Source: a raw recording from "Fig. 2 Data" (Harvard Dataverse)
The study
The authors characterise the maturation time of fluorescent proteins in living cells. In this experiment (2014-02-16), bacteria (E. coli, inferred) grow in linear tracks of an agarose microfluidic chip shared by three strains: mut1 and mut2 (inferred GFPmut1 and GFPmut2) and MG (inferred non-fluorescent MG1655 parent, autofluorescence control).

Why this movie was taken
It is one of 20 cropped tracks in the collection, here mut1, track 5 of field 5; promoter not recorded. The track is 100 µm long and 1.2 µm deep, with flow gutters at its ends (layout inferred). M9-based medium, logged 34.5 °C, 40x objective. Top panel: phase contrast (cells dark). Bottom: GFP channel, same place and time (brighter = more signal, including autofluorescence). 300 frames, one every 3 min (minutes inferred), 0 to 897 min; 0.099 µm per pixel. No stimulus or medium switch is recorded. Fluorescence is smoothed and background-subtracted per frame, with fixed contrast and no bleaching correction; uneven glow may remain. Loose cells outside the track may be another strain.

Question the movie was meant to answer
Not stated for this file; it can be asked how the cells in the track grow and divide, and whether their GFP signal differs between cells or over time.

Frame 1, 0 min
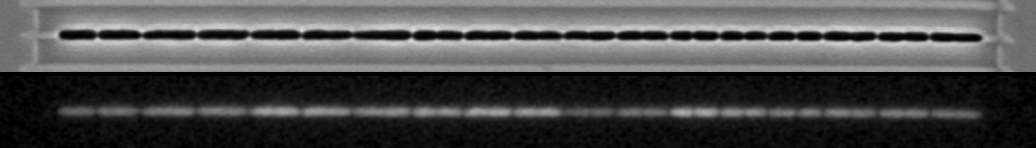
A single file of rod-shaped bacteria, inferred to be E. coli carrying GFPmut1, nearly fills the agarose track, so growth here is confined to one dimension. Each rod normally elongates by inserting new wall along its sides, then an FtsZ-guided septum splits it at mid-cell. Because daughters cannot pass one another, relatives stay adjacent, and growth inside the line should push the outermost cells into the end gutters, where flow would remove them. GFP brightness reflects synthesis, oxygen-dependent chromophore maturation and dilution by growth, since folded GFP is generally stable. With no switch recorded, the movie can test whether growth and GFP hold steady and how far cells differ.

The population already looks healthy and unsynchronised: about 25 smooth, phase-dark units, of which 11 are undivided rods of about 4–6 µm and 14 are short units of 2.3–2.9 µm, many joined at shallow constrictions that are probably recent or nearly complete divisions. The line spans about 90 µm and stops just short of both ends. Every cell gives signal above background, filling its length as expected for a soluble cytoplasmic protein, but levels differ. Neighbours often match, with groups at about 40–48 counts flanking a distinctly dim pair at about 23–29. Those matches probably reflect sisters inheriting similar GFP pools, though ancestry is not yet visible. Tracks of the inferred GFP-free parent on the same chip start at about 5–6 counts against 33 here, so autofluorescence is only about a sixth of the mean and even the dim pair is mostly GFP.

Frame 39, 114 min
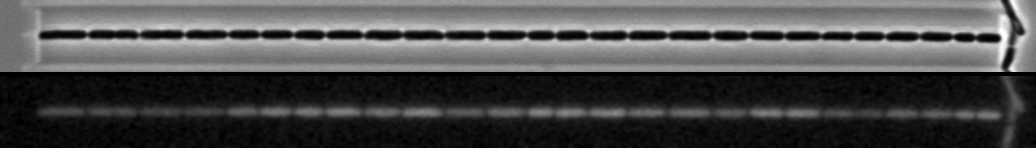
The cells are growing exponentially in a full track, and the surplus leaves. The dim pair from the first note, each already constricted, had split into four separate dim rods by 18 min, supporting inherited GFP pools over chance matching. That block lengthened about 1.5-fold in 18 min, as did its neighbours, implying doubling in about 30 min; over the whole interval it is nearer 34 min.

At that pace biomass would rise roughly tenfold by now, yet the line still spans about 90 µm. Cells move mostly away from the gutter that later holds loose cells, and rods repeatedly protrude past the opposite end, as at 39 and 75 min; the line later ends inside the track again, so flow probably took them. Today's cells trace back to a stretch of about 8 µm, two or three rods lying 11–19 µm inside the loose-cell mouth at the start.

Mean fluorescence has fallen by nearly 30%, from about 33 to 24 counts, with new bright and dim runs along the line. Those founders were of ordinary brightness (about 31–34 counts), so loss of bright lineages does not explain the fall; it happened within the surviving lineage. Lower production per unit growth is likely, although bleaching is not excluded. Growth alone would have diluted stable GFP about tenfold, so synthesis and maturation clearly continue.

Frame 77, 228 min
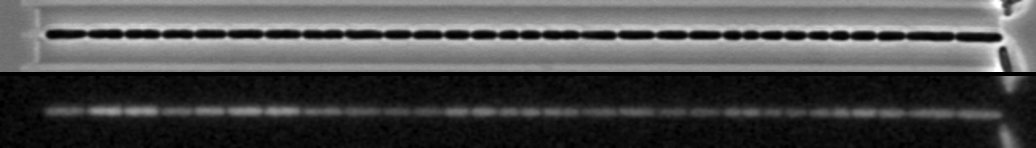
The full track still grows steadily, but for now it exports progeny mainly one way. From 189 to 228 min the rod beside the loose-cell gutter appears to stay put: it elongates from about 4 to 6 µm, then becomes two rods, and pushes its neighbours toward the opposite gutter. Cells farther from it travel faster because all the growth in between adds up. Export can reverse, since rods protruded at the far end at 132 min and at the loose-cell end at 153 min; gutter obstruction or flow may decide which. So a cell at the track end, and not only an interior one, can become a founder.

A bright trio at 189 min becomes six cells by 210 min, with matching sister pairs. The six, now longer and still patterned bright–dimmer–bright, lie near the exit at 228 min. This strongly supports inherited GFP pools. The group's stretching suggests doubling in about 35–45 min, somewhat slower than my earlier estimate. Overall signal persists without a clear trend, so synthesis probably still balances dilution.

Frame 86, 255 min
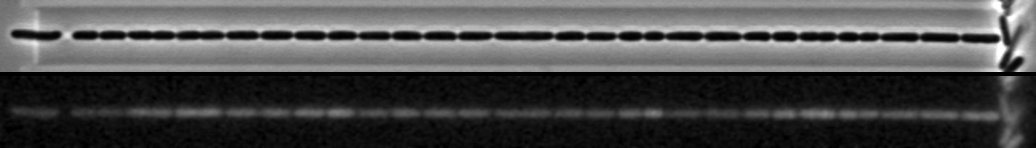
The line again exports at both ends, then mainly away from the loose-cell gutter. The rod at the loose-cell end separates from its neighbour and juts into that gutter by 234 min. Growth behind closes the gap, and the rod appears as two daughters by 240 min; by 246 min only the inner one remains. Thus an end cell can seed the track while losing one daughter. From then on, its outer pole stays at the mouth while growth drives cells the other way.

The bright lineage is at that opposite exit by 240 min and gone by 246, and a dim rod now protrudes there. This end therefore dims through lineage loss, not evident GFP shutdown. Inherited patches farther inside spread apart about 1.6-fold over 27 min, implying doubling near 38 min, so growth looks steady. Protruding rods twice stand about 1 µm clear of the line, more than contact pushing explains; flow probably pulls them away. Loose rods now crowd the other mouth and may hinder export there.

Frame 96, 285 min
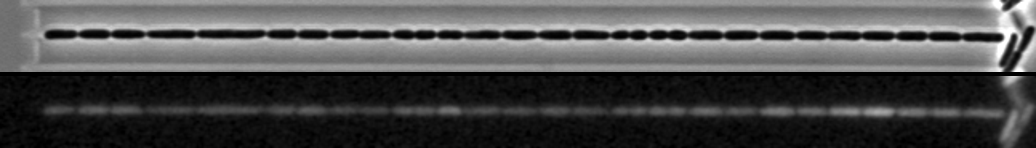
Export stays biased away from the loose-cell gutter, while steady growth refills the line. The protruding rod is gone by 261 min, and the brighter lineage behind it has left by 276. From 255 to 279 min the rod at the opposite mouth divides but stays put, and a bright cell mid-track moves about 1.55-fold farther from it, again implying doubling near 38 min. The cell order at 285 min indicates that the outermost daughter then left, so crowding loose rods do not fully block that exit. They grow too: the longer one appears as two by 285.

GFP is not simply inherited. The third rod from that mouth, unremarkable at 255 min, yields two sisters that become the brightest pair in the line. A burst of synthesis shared through their mother probably explains this, though focus or background could contribute. Conversely, the mid-track bright cell appears to elongate little while its dimmer neighbour nearly doubles and divides; slow growth, hence weak dilution, may help keep it bright.

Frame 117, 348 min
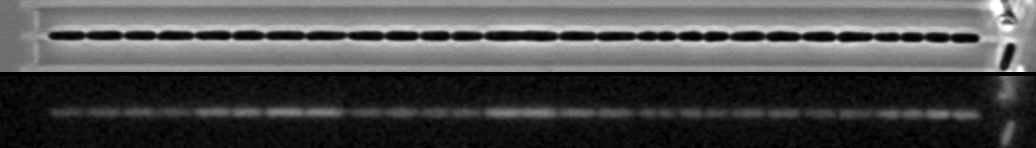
The track now exports progeny at both ends, so the balance point lies mid-line. The brightest pair from 285 min moves toward the loose-cell gutter and becomes four bright rods by 306 min; two already stand clear of the line, and all four are gone by 318. Inheritance kept that patch bright, but position removed it. Several rods at the opposite end are also lost, including four between 318 and 327 min. Loose rods come and go at their mouth while cells keep leaving, so crowding there is at most a weak barrier.

From 327 to 348 min a bright mid-track rod barely moves while its neighbours spread both ways, making it a favoured founder. It roughly doubles in length from 318 to 348 min, to about 7 µm, and now shows a faint central constriction. It stays bright meanwhile, so synthesis probably keeps pace with dilution, and slow growth is not required for brightness. Spacing between inherited patches also implies doubling near 30–35 min, slightly faster than my 38 min estimate, though cell-edge errors could explain part of that difference.

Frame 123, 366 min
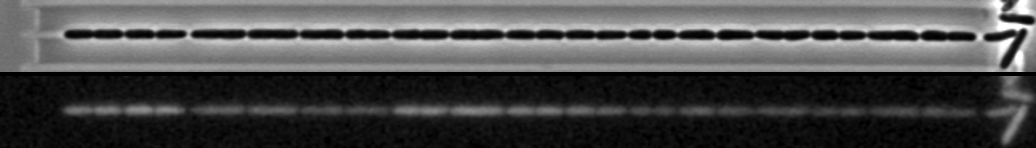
Growth still pushes progeny out of both ends, but the balance point has moved off the bright mid-track founder. Its daughters elongate and travel about 7 µm away from the loose-cell gutter, while short, dim rods nearer that gutter barely move until about 363 min. The bright rod's favoured status was therefore temporary.

The bright founder's block and its dim neighbours each lengthen about 1.5-fold in 18 min, implying doubling near 30 min and no clear link between brightness and growth. A loose gutter rod elongates similarly.

Away from that gutter, four dimmer rods and then two bright ones leave. The two remaining bright rods divide, keeping four bright cells at this exit. One departing rod appears in phase but not GFP at 357 min, so flow probably removed it between exposures. At the opposite end the bright patch also empties; by 366 min its last member stands clear of the line, resting against a loose rod, which may slow its removal.

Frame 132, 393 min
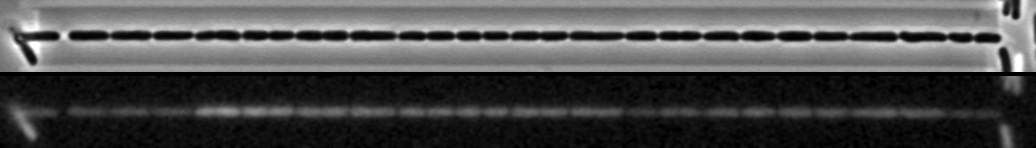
The track keeps exporting at both ends until about 390 min, when the balance point moves to the loose-cell mouth. Until then a dim mid-track pair hardly moves, while rods leave the loose-cell end one or two at a time. The last end rod then appears as two and stays put from 390 to 393 min, so growth drives the whole line the other way.

The bright founder's block lengthens about 1.8-fold, and the dim group ahead of it similarly, implying doubling near 30 min and again no link between brightness and growth. The block's leading edge is carried about 19 µm toward the opposite exit. There the four bright rods leave, then their successors; one dim rod now stands clear of the line.

Those successors descend from two rods that looked dimmer at 366 min but brighter by 378, despite growing. A synthesis burst is possible, though focus may contribute; exit position alone is unlikely, since the dim rods now there stay dim.

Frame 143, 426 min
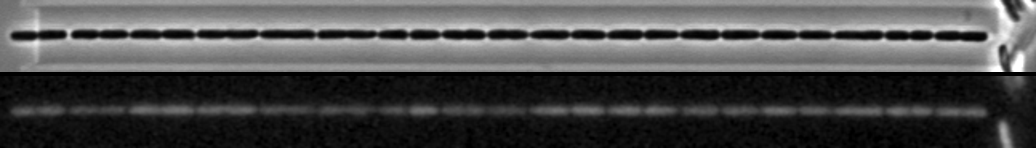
The line keeps doubling about every 31 min and exports at both ends again. The small rod holding the loose-cell mouth stays put through 399 min but is lost by 405. Both line ends then sit inside the track, and the opposite gutter has also cleared, so flow probably swept off exposed cells. The balance point moves inward, to roughly 6–24 µm from the loose-cell mouth, so most of the line still travels the other way. An end rod reaches a loose rod at 414 min, projects beyond the mouth by 420 and is gone by 426, again showing that loose cells are a weak barrier.

The bright founder's block empties through the opposite exit. Behind it, two moderately bright rods appear as four by 426 min, carried more than 20 µm outward. They and their dimmer neighbours lengthen about 1.5-fold in 18 min, so brightness again shows no growth cost. The bright peak fades mainly through lineage loss.

One short, dim mid-line rod starts to break the family pattern. It reads only about 12–14 counts through 414 min, then doubles to about 26 by 426 while lengthening nearly 1.5-fold from 408 min and while the rods on either side stay near 17. Since growth should have diluted it, a burst of GFP synthesis in that cell is the likely cause.

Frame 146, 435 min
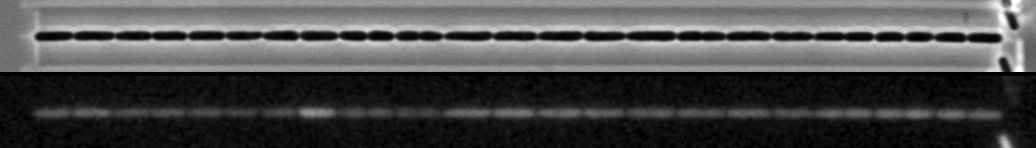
The line keeps growing, but its balance point slides from roughly 10–12 µm inside the track to the loose-cell mouth, so by 435 min progeny again leave only by the opposite exit. The rod at that mouth lengthens by about a fifth, yet its outer pole advances only 0.7, 0.4, then 0.2 µm per 3 min. A loose rod nearly touches it at 432 min but has withdrawn by 435, so that contact alone doesn't explain the stall.

At the opposite gutter six rods are lost, including the outer two of the four moderately bright relatives. A gap opens behind the protruding pair before it goes, supporting removal by flow.

One mid-track rod becomes distinctly the brightest while lengthening about 1.25-fold and travelling 10 µm. Its immediate neighbours stay dim, so focus alone is unlikely; probably this cell is making or maturing GFP faster than growth dilutes it. Its spacing from the mouth implies doubling near 32 min, so growth is essentially unchanged.

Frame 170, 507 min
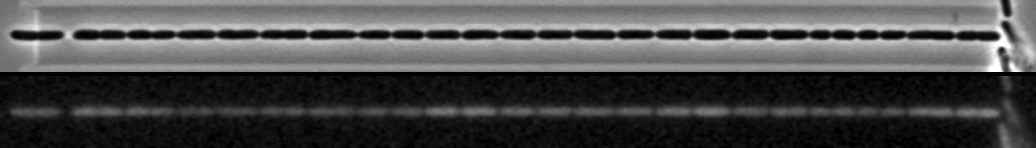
The line keeps doubling about every 30 min, and its balance point swings inward and then settles again at the loose-cell mouth. The end rod touches two very bright loose rods at 447 min yet is gone by 459, and another end cell is lost by 471, leaving about 2 µm of empty track. The remaining end rod advances into that space while the balance point lies roughly 13 µm inside. From 483 min its two daughters hold the mouth, together lengthening about 1.7-fold by 507, so growth drives everything else the other way. If they stay, their descendants could fill the track in about 100 min.

The bright rod from 435 min becomes two equally bright sisters by 447, carried 19 µm outward and lost by 459. No later track cell stands out as strongly, so export removed that high-GFP lineage. Weaker bright patches persist while stretching outward, so GFP production still roughly matches dilution. The strikingly bright loose rods may be another strain. At the opposite exit, one rod now stands clear, probably being pulled away by flow.

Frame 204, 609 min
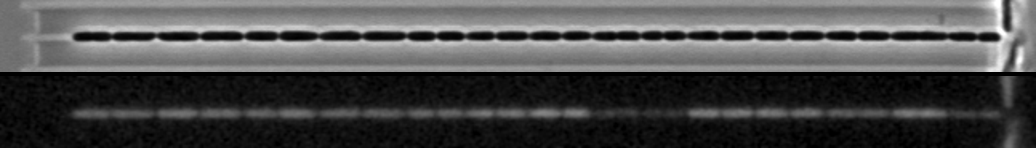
The line keeps doubling about every 31–33 min, but the pair holding the loose-cell mouth does not refill the track as I thought it might. Both sisters, still bright, lengthen in place until 525 min; the outer appears lost by 540 and the inner by 558. The balance point moves about 10 µm inside, then roughly 27 µm by 576 min, so both ends export. From 591 min it is back at the mouth: the dim end rod becomes two without advancing, and growth pushes the rest away. Cells left past both a clear and a crowded gutter, so loose rods alone do not explain these switches.

One mid-line rod, unremarkable at 525 min, brightens while growing and is carried out as a very bright pair by 558, probably after a burst of GFP synthesis. Conversely, a dim rod near the balance point hardly moves, then yields two dim rods by 591 and four by 609. Low GFP therefore persists across divisions without slowing growth: neighbouring brighter rods lengthen similarly, about 1.5-fold in 18 min.

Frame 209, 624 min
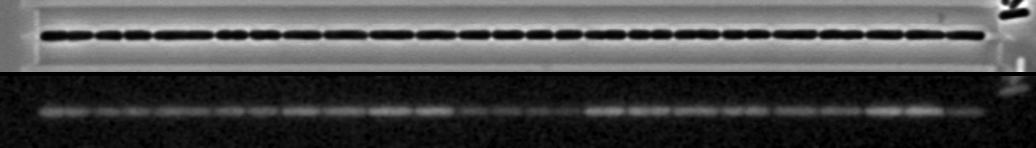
The track switches from one-way export back to export at both ends, just as the loose rods clear the mouth. Through 621 min the end rod stays put against loose rods lying across the gutter, so growth sends about five rods out of the opposite exit, where those protruding are probably taken by flow. By 624 min the loose rods have shifted and the end rod is gone. Its sister moves about 1 µm outward, and the balance point lies roughly 17 µm inside. This timing favours partial blockage by loose rods more than I allowed earlier, although one flow change could have removed both.

The line keeps doubling about every 33–35 min. The four dim rods lengthen about 1.3-fold in 15 min, against nearly 1.4-fold for their brighter neighbours, close to edge error. Faster dilution therefore does not explain their dimness; lower GFP production, carried through the lineage, probably does. Near the mouth, a constricted bright rod separates into equally bright sisters, as expected for shared cytoplasm.

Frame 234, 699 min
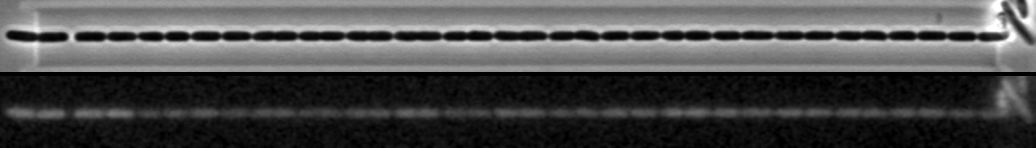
One cell breaks out of the dim lineage, showing that low GFP is heritable but not locked in. The third of the four dim rods brightens by 636 min while lengthening about a fifth, and its probable sister stays dim, so focus or slower dilution cannot explain it; a burst of GFP synthesis probably does. Two equally bright daughters follow by 648 min, and the whole family has left through the exit away from the loose cells by 699.

The family lengthens about 2.2-fold in 36 min, implying doubling near 32 min, unchanged. Both ends export, and the balance point moves from roughly 11 µm inside the loose-cell mouth around 650 min to 33–39 µm after 660. Cells therefore leave fastest there while loose rods crowd that gutter, which weakens the partial blockage I favoured at 624 min.

The line ends dimmer and more even, largely because bright lineages at both ends are lost; uneven glow near the loose cells may contribute.

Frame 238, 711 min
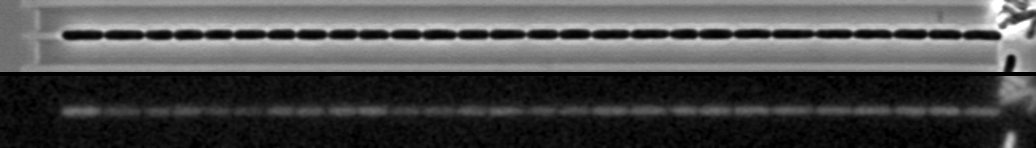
The line keeps growing and exporting at both ends, but hardly any new divisions begin. Nine rods leave, three through the loose-cell mouth and six through the other. At least four rods on the side away from the loose cells enter the interval with shallow central constrictions and finish separating by about 705 min; after that no clear new constriction follows. With departures outpacing these separations, units inside the track fall from about 33 to 28, and mean length rises from roughly 3.0 to 3.4 µm, while spacing between inherited GFP patches implies doubling near 33 min. An unsynchronised line would keep starting divisions, so these cells are probably in similar cycle phases: many were short, recently separated sisters at 699 min, as expected for descendants of few founders.

The balance point ends near mid-line, about 50 µm from the loose-cell mouth, after lying roughly 20–38 µm inside. At that mouth the line retreats by 705 min, advances about 2 µm by 708, then loses its end rod by 711, so loose rods still don't block export.

The bright group at the opposite exit leaves by 705. Inside, bright and dim pairs keep their order as they stretch, so GFP differences remain inherited. A dim pair now barely moves, favouring it as founder.

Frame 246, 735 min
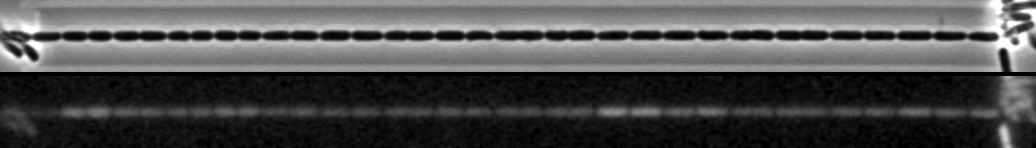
The pause in new divisions gives way to a cluster: about 27 rods become roughly 33, although both ends keep losing cells, and mean length peaks near 3.6 µm around 720 min, then falls to about 3.0. Constrictions multiply in the half nearer the loose cells by 720–723 min and through the other half by 732, supporting my guess that these few-founder relatives are in similar cycle phases. Growth is unchanged, with doubling near 33 min.

A moderately bright mid-line rod divides by about 723 min. Its two daughters then brighten together, from about 24 to 36 counts by 735, while lengthening about 1.25-fold over 12 min; their probable cousins stay dimmer. Focus alone is unlikely; the sisters probably inherited immature GFP or messenger RNA from a synthesis burst in their mother.

The balance point wanders between about 25 and 60 µm from the loose-cell mouth. The dim pair stays within about 1.5 µm of its place and now appears as four, so it still leads as founder. Loose rods newly collect at the opposite gutter, possibly because flow clears it less well.

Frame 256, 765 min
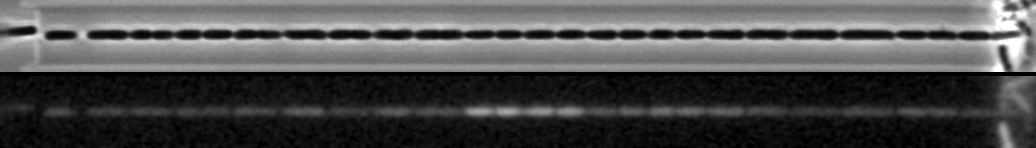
The track keeps exporting at both ends, but the dim mid-line founders lose their privileged place. They are carried roughly 20 µm away from the original loose-cell mouth, while a moderately bright rod about 27 µm inside it barely moves until 756 min and divides there. The balance point then shifts to within about 5 µm of that mouth by 759 and near 12 µm by 765.

The two bright sisters become four by 756 min, and their block lengthens about 1.9-fold in 30 min, implying doubling near 32 min. They stay bright, so leftover immature GFP or messenger RNA from their mother, my earlier guess, is probably insufficient; raised synthesis likely continued.

Dim rods beside them, toward the opposite exit, are now long and undivided, so division timing looks coordinated within families rather than line-wide. At that exit cells leave past the loose rods, most of which soon clear, weakening my suggestion of poor flow there. The end rod now stands free of the line.

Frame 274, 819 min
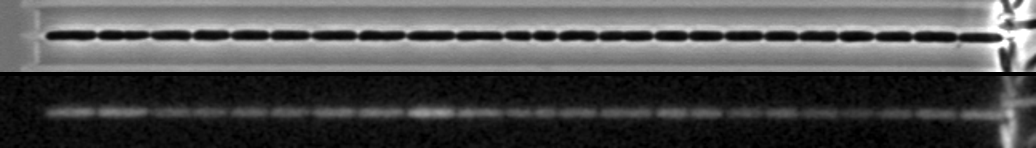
The bright family leaves because growth carries it out, and its GFP also falls, suggesting its synthesis burst has ended. Its four rods become eight by 801 min and lengthen about 2.1-fold in 36 min, so doubling stays near 34 min. They dim unevenly from about 792 min, as expected if dilution outpaces new GFP; raised synthesis evidently did not last. After a roughly 42 µm journey, only two members remain, at the exit away from the original loose-cell mouth.

Nearer mid-line, a moderately bright rod appears as two by 801 min. One daughter becomes the brightest cell by 819 while its sister does not, although both lengthen similarly. Sisters therefore start nearly alike but can diverge, probably through a burst in one after separation.

Both ends export after 783 min, when the end rod at the original loose-cell mouth is pulled clear and lost. A dim pair about 12 µm inside becomes four there, its mouthward edge nearly stationary: the new likely founders. One of these four then leaves the dim state: at about 8–11 counts until 804 min, it doubles to about 21 by 819 while lengthening 1.3-fold, and its relatives brighten less. Low GFP is again heritable but escapable. At the opposite mouth, many cells leave past a loose rod touching it.

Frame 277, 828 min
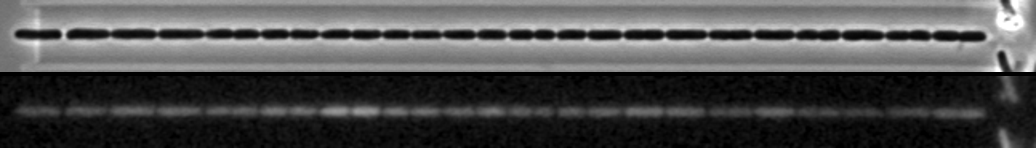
The high-GFP family finishes leaving while a new one starts from the brightest mid-line rod. Of the old family's last two members, the outer is lost by 822 min; the inner appears as two at 825, protruding into the gutter away from the loose cells, and both are gone by 828. The next rod there now stands about 0.6 µm clear of the line, so flow is probably pulling it off.

The brightest rod grows about 1.2-fold in 9 min and becomes two equally bright cells, as expected if both share its cytoplasm. Its dimmer neighbours lengthen similarly, and spacing implies doubling near 32–34 min, unchanged. Growth carries this pair about 8 µm outward.

At the loose-cell mouth, most loose rods clear by 822 min; the end rod protrudes, then is gone by 825. Clearance precedes loss here, though one flow change could explain both. The balance point settles about 20 µm inside, at the inner edge of a dim run, so the likely founders' mouthward members now drift toward that exit.

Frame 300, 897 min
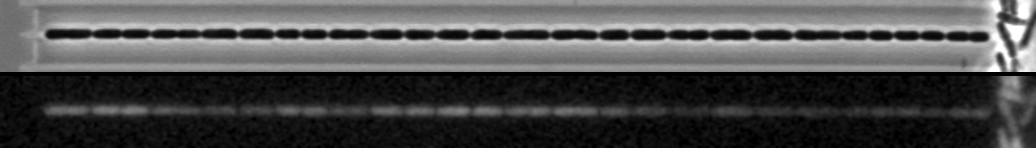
The founder zone settles in the dim lineage nearer the loose-cell mouth, from which growth keeps feeding both exits until the recording ends. The balance point wanders about 2–25 µm inside that mouth. From 873 to 897 min it averages near 15 µm, where dim rods lengthen and divide with little net movement. They read about 10 counts, still roughly twice the level of GFP-free parent tracks on this chip, so their GFP is low but not absent.

These relatives divide nearly together: four adjacent rods each appear as two by 864 min, and several descendants split again by 897, roughly one doubling later. Farther out, patch stretching gives doubling near 34–35 min, essentially unchanged.

The brightest pair has left through the opposite exit by 852 min. The rod that had brightened out of the dim run becomes two by 834 and four by 879 min, all holding about 25–35 counts. Its line lengthens about threefold from 828 min without dimming, so raised production is being sustained across divisions, unlike in the earlier bright family that faded.

At 864 min an end pair stands about 1.5 µm clear of the line, then is lost, supporting removal by flow. Another end rod appears lost by 897 despite crowded loose rods. Growth thus holds over 15 h, while position decides which GFP lineages remain.

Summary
E. coli rods, inferred to carry GFPmut1, grow in a single file that fills the track. Each rod elongates and divides, and growth pushes the surplus into both end gutters, where flow probably removes it. Doubling is about 30–35 min for most of the 15 h, fastest (about 31 min) between 360 and 480 min, with one slower spell of about 40 min between 180 and 240 min. Line length stays about 90 µm.

Cells near the point where outward pushes balance barely move, so they become founders. That point wanders, but stays on the loose-cell half: median 16 µm inside that mouth, at the mouth around 228, 507 and 600 min, reaching mid-line around 340 and 711 min, and about 15 µm inside at the end. Turnover is fast: the whole line descends from about three rods living 2 h earlier, and from one or two living 2.5–3 h earlier.

GFP falls by nearly 30% in the first 2 h and about 40% by 4 h, then holds at roughly 18–23 counts. It persists through many doublings, so synthesis and maturation roughly replace what growth dilutes. Relatives share brightness: the dim pair at 0 min gave four dim rods by 18 min. Single cells can rise steeply, about twofold or more within 25 min, around 285, 435, 555, 639, 735 and 819 min, and one bright family fades after 792 min. Export then removes bright and dim families alike.

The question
The movie answers this well for growth. Rods lengthen, constrict and separate throughout, and similar full lines at 0, 348, 711 and 897 min show steady replacement. GFP clearly differs between cells, mostly as family patches: adjacent rods are similar, and the similarity is gone by about four cells. It also changes within lineages, as when one of two sisters brightened between 801 and 819 min. Over time the line dims early and then shows no steady trend; its relative spread is about the same at 711 min as at 0, and larger at 897. GFP-free parent tracks on the same chip read about 5 counts, against about 22 here, so roughly three quarters of the mean signal is GFP, and about half in the dimmest rods. The early dimming also appears in two other GFPmut1 tracks of the same field but not in the parent tracks; lower production or bleaching could cause it. Maturation time cannot be measured here, because synthesis is never stopped.

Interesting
1. Low GFP passes through several divisions, yet single dim rods escape it: one rose threefold, from 12 to 36 counts, between 408 and 435 min while growing 1.8-fold, another escaped by 639 min while its probable sister did not, and a third rose between 804 and 828 min and founded a lasting bright patch. Bursts of expression on top of inherited protein, or switching between slow expression states, could explain this. Rises this steep also suggest that GFPmut1 matures fast compared with the doubling time. Confidence is high for inheritance and for the rises, moderate for bursts. Test with full lineage tracking, a second-colour reporter and messenger RNA counting.

2. Founders seem chosen by position, not growth: median doubling is 33 min in the dimmest rods and 35 min in the brightest, a small difference. Models of open one-dimensional channels predict just this, with central cells founding long-lived lineages, fast fixation and weakened fitness effects [PMC10718426]. What sets the balance point is less clear. It lies on the crowded-gutter side in this and two other tracks of the field, and off-centre much less in a track with both gutters clear, yet within this movie it does not move toward the mouth when more loose rods collect there. Confidence is high for position, low for the cause of the bias. Test by varying flow and gutter crowding with neutral two-colour strains.

3. Divisions come in waves. Mean rod length rises and falls about once per doubling, most regularly from 636 to 873 min, and swings nearly twice as far as independent cells would allow. The lull at 699–711 min and the burst by 735 are one such cycle, and relatives split together near 864 and 897 min. Recent shared ancestry probably preserves cycle phase; correlated division times among cousins are known in bacteria [PMC9822260]. Confidence is moderate to high for the waves, moderate for the cause. Test with an FtsZ or replisome marker, comparing division-time correlations between relatives and unrelated neighbours.

